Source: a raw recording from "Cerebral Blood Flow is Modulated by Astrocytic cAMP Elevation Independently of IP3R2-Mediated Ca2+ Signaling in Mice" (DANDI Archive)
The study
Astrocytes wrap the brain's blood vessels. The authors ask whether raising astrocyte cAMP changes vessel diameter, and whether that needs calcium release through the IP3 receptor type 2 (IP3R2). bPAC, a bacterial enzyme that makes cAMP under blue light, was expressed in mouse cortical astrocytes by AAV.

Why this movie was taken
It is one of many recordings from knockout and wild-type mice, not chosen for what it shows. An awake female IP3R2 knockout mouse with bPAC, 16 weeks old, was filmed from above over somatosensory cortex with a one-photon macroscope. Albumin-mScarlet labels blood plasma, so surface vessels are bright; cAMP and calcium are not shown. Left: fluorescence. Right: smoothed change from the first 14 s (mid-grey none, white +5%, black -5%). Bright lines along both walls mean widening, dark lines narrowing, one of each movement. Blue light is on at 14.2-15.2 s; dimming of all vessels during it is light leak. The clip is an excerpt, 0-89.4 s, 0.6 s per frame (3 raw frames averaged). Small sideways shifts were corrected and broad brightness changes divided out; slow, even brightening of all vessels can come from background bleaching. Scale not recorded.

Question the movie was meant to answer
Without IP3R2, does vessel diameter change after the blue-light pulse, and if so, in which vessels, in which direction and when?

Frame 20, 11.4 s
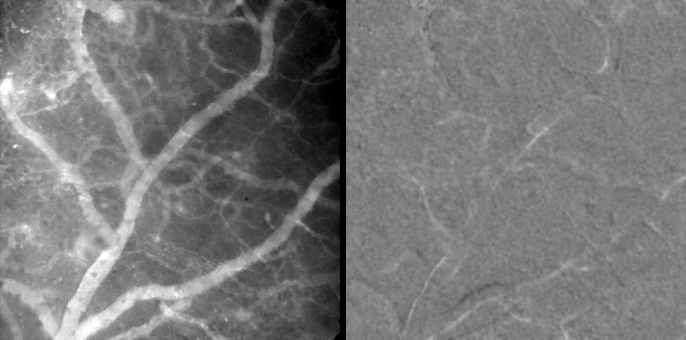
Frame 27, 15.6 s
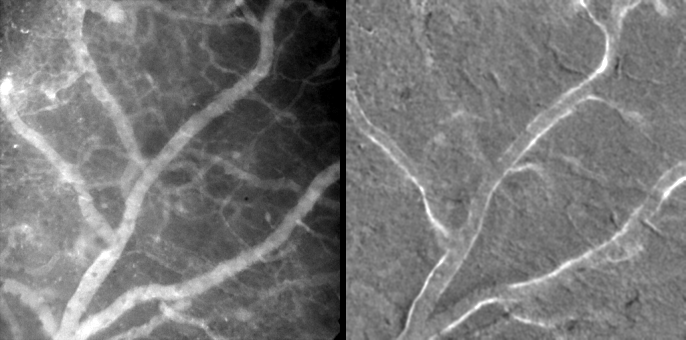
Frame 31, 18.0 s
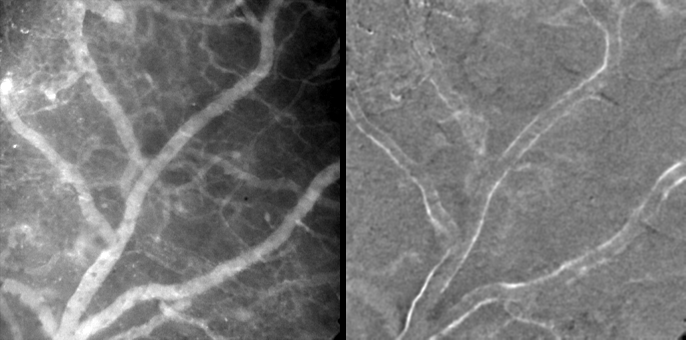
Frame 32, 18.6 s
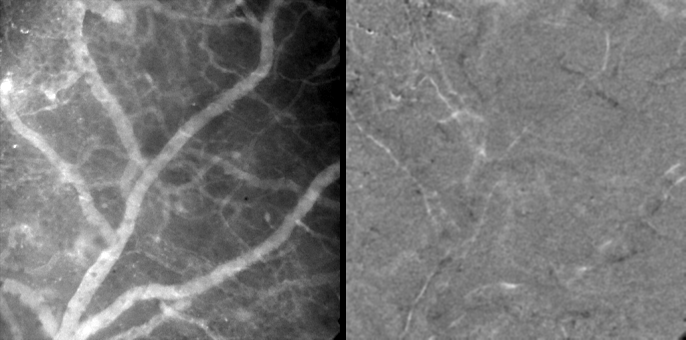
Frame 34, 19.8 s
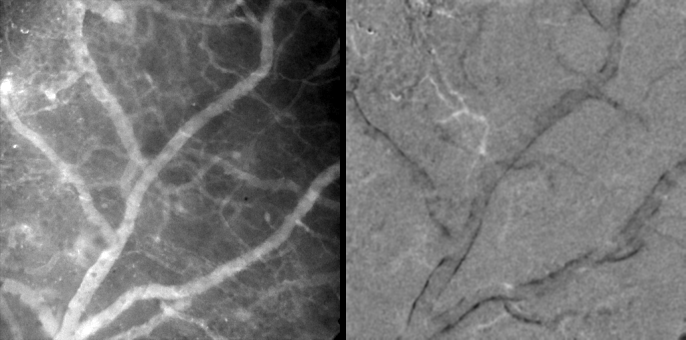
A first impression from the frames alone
Large, light-timed arterial dilation in an IP3R2 knockout that ends before bPAC activity should. Seen: the trunks only dim at 14.4 s, widen by about 6% at 15.0 s, peak at about 18% at 16.8-17.4 s (27% in the opposite trunk) and are nearly back by 18.6 s. Established: a brief flash leaves bPAC making cAMP with a time constant of about 10 s (PMC8522238), and blue light alone can dilate arterioles in mice (PMC5290324). Inference: IP3R2 is not needed for this dilation. Its end does not follow enzyme activity, so startle, direct photorelaxation, or a cAMP trigger ended by other controls are all open.

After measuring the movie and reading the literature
Brain arteries briefly widen after blue flash
In both recordings of one awake mouse lacking a major astrocyte calcium-release channel, surface arteries widened for two to three seconds after a one-second blue flash, much as they did at other moments without a flash and as reported before in mice with no light-activated protein.

The tests that would identify the cause, bPAC-negative mice given the same flash, shielded light and behaviour records, are not available in the movies offered. What follows establishes a response, not its mechanism.

Surface arteries of this awake IP3R2 knockout mouse widened just after the flash. Median width across 50 arterial segments peaked at 15.7 % near 16.8 s and fell through half of that at 18.0 s. In the clearest leak frame the vessels dim without widening, and both walls move outward, so leak and sideways shift do not explain it. The opposite trunk reached 12-17 %, not 27 %.

The dilation is timed to the flash in 2 of 2 recordings of this mouse: none of 123 other start times equals it, in any of six settings, though once only narrowly. Across the five mice the count is one. One wild type and one other knockout show suggestive rises that their own unprompted events match or exceed; another wild type, whose arteries do move at other times, shows no clear response; and the last knockout shows no arterial events at all, so its negative says nothing.

The reader thought the early ending was odd for bPAC. It need not be. The same arteries widened at 33.6 s with no flash, in the same proportions along the tree (r = 0.85) and for about as long (2.55 against 2.64 s). I do not claim a fixed duration: unprompted events across three movies lasted about 1.1-3.0 s, and the three flash events 1.2-2.6 s. The flash response lies within the range of ordinary arterial events, and its end is not a readout of cAMP.

A near-identical preparation gives the nearest precedent: opsin-free awake mice dilated 17.9 % to an LED flash, attributed to seeing it (PMC10487464). I favour sensory or startle hyperaemia (about 60 %), over fast astrocyte cAMP (about 20 %), direct photorelaxation (about 13 %; PMC5290324), chance (about 5 %) and artefact (below 2 %). That IP3R2 is not needed for this dilation holds for this mouse, but evoked hyperaemia without IP3R2 is known (PMC3681769), and the source title states the cAMP version; the paper itself could not be opened.

Processing: averaging three raw frames blurs timing to about 0.6 s but cannot create widening; brightness division scales each frame broadly, and widths are re-normalised locally. The excerpt (raw frames 255-704 of 1600) holds one pulse, so the rate of unprompted events rests on 89 s.

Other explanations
1. Astrocyte bPAC-cAMP without IP3R2: about 20 %. For: the source title says cAMP modulates blood flow independently of IP3R2; bPAC-driven currents in neurons can peak in 1.2 s (PMC8522238). Against: opsin-free mice dilate too in print; no sustained arterial dilation here. The early ending is weak evidence: the 10 s is a half-time of a channel current in neurons, not an enzyme time constant in astrocytes.
2. Direct relaxation of arterial muscle by blue light: about 13 %. For: arterioles but not veins dilate in opsin-free mice (PMC5290324). Against: its mean threshold is 12.5-25 mW/mm2, while PMC10487464's 3 mW over 2 x 2 mm is about 0.75 (my arithmetic); power here is unknown. It should not fail in WT 16130411 unless light delivery differs.
3. Chance vasomotion: about 5 % in this mouse; it cannot be excluded in WT 16130402 and KO 16130416.
4. Leak or motion artefact: below 2 %.

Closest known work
PMC10487464 (opened), nearest: transient arteriolar dilation to an LED flash in awake opsin-free (17.9 %) and Opto-alpha1AR (14.5 %) mice, attributed to seeing the light. Differs: no bPAC, no IP3R2 knockout, 3 s light, about 10 s response. Left as new: only that it occurs in one IP3R2 knockout mouse.
PMC3681769 (opened): whisker-evoked and basal-forebrain-evoked flow increases persist in IP3R2 knockouts. Differs: no light.
PMC5290324 (opened): blue light dilates arterioles, not veins, in opsin-free mice. Differs: anaesthetised, higher irradiance.
PMC4468581 (opened): astrocyte ChR2 raises blood flow with 0.7 s onset. Differs: channel, anaesthetised.
PMC6981284 (opened): startling air puffs raise astrocyte calcium without detectable cAMP. Differs: no vessels.
PMC8522238 (opened): bPAC kinetics in neurons.

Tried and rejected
My own first reading, that flash and unprompted dilations share one fixed duration: rejected. Widths at half-maximum are 2.64 s (flash) and 2.55 s (33.6 s) but 1.50 and 1.37 s later in this movie; 1.80 s (flash) against 2.96 and 1.94 s in 16130426; 1.21 s (flash) against 2.12 and 2.83 s in WT 16130402. The pattern match being due to vessel width or outliers: rejected (0.84). Genotype effect: not testable with these counts. Light leak and translation: rejected. Reader's 27 % in the opposite trunk: not reproduced. Sustained post-flash dilation: absent. Local motion as proof of startle: rejected, as leak lowers contrast in the same frames. Slow widening in KO 16130416 and 16130418: not pulse-timed, may be background bleaching.

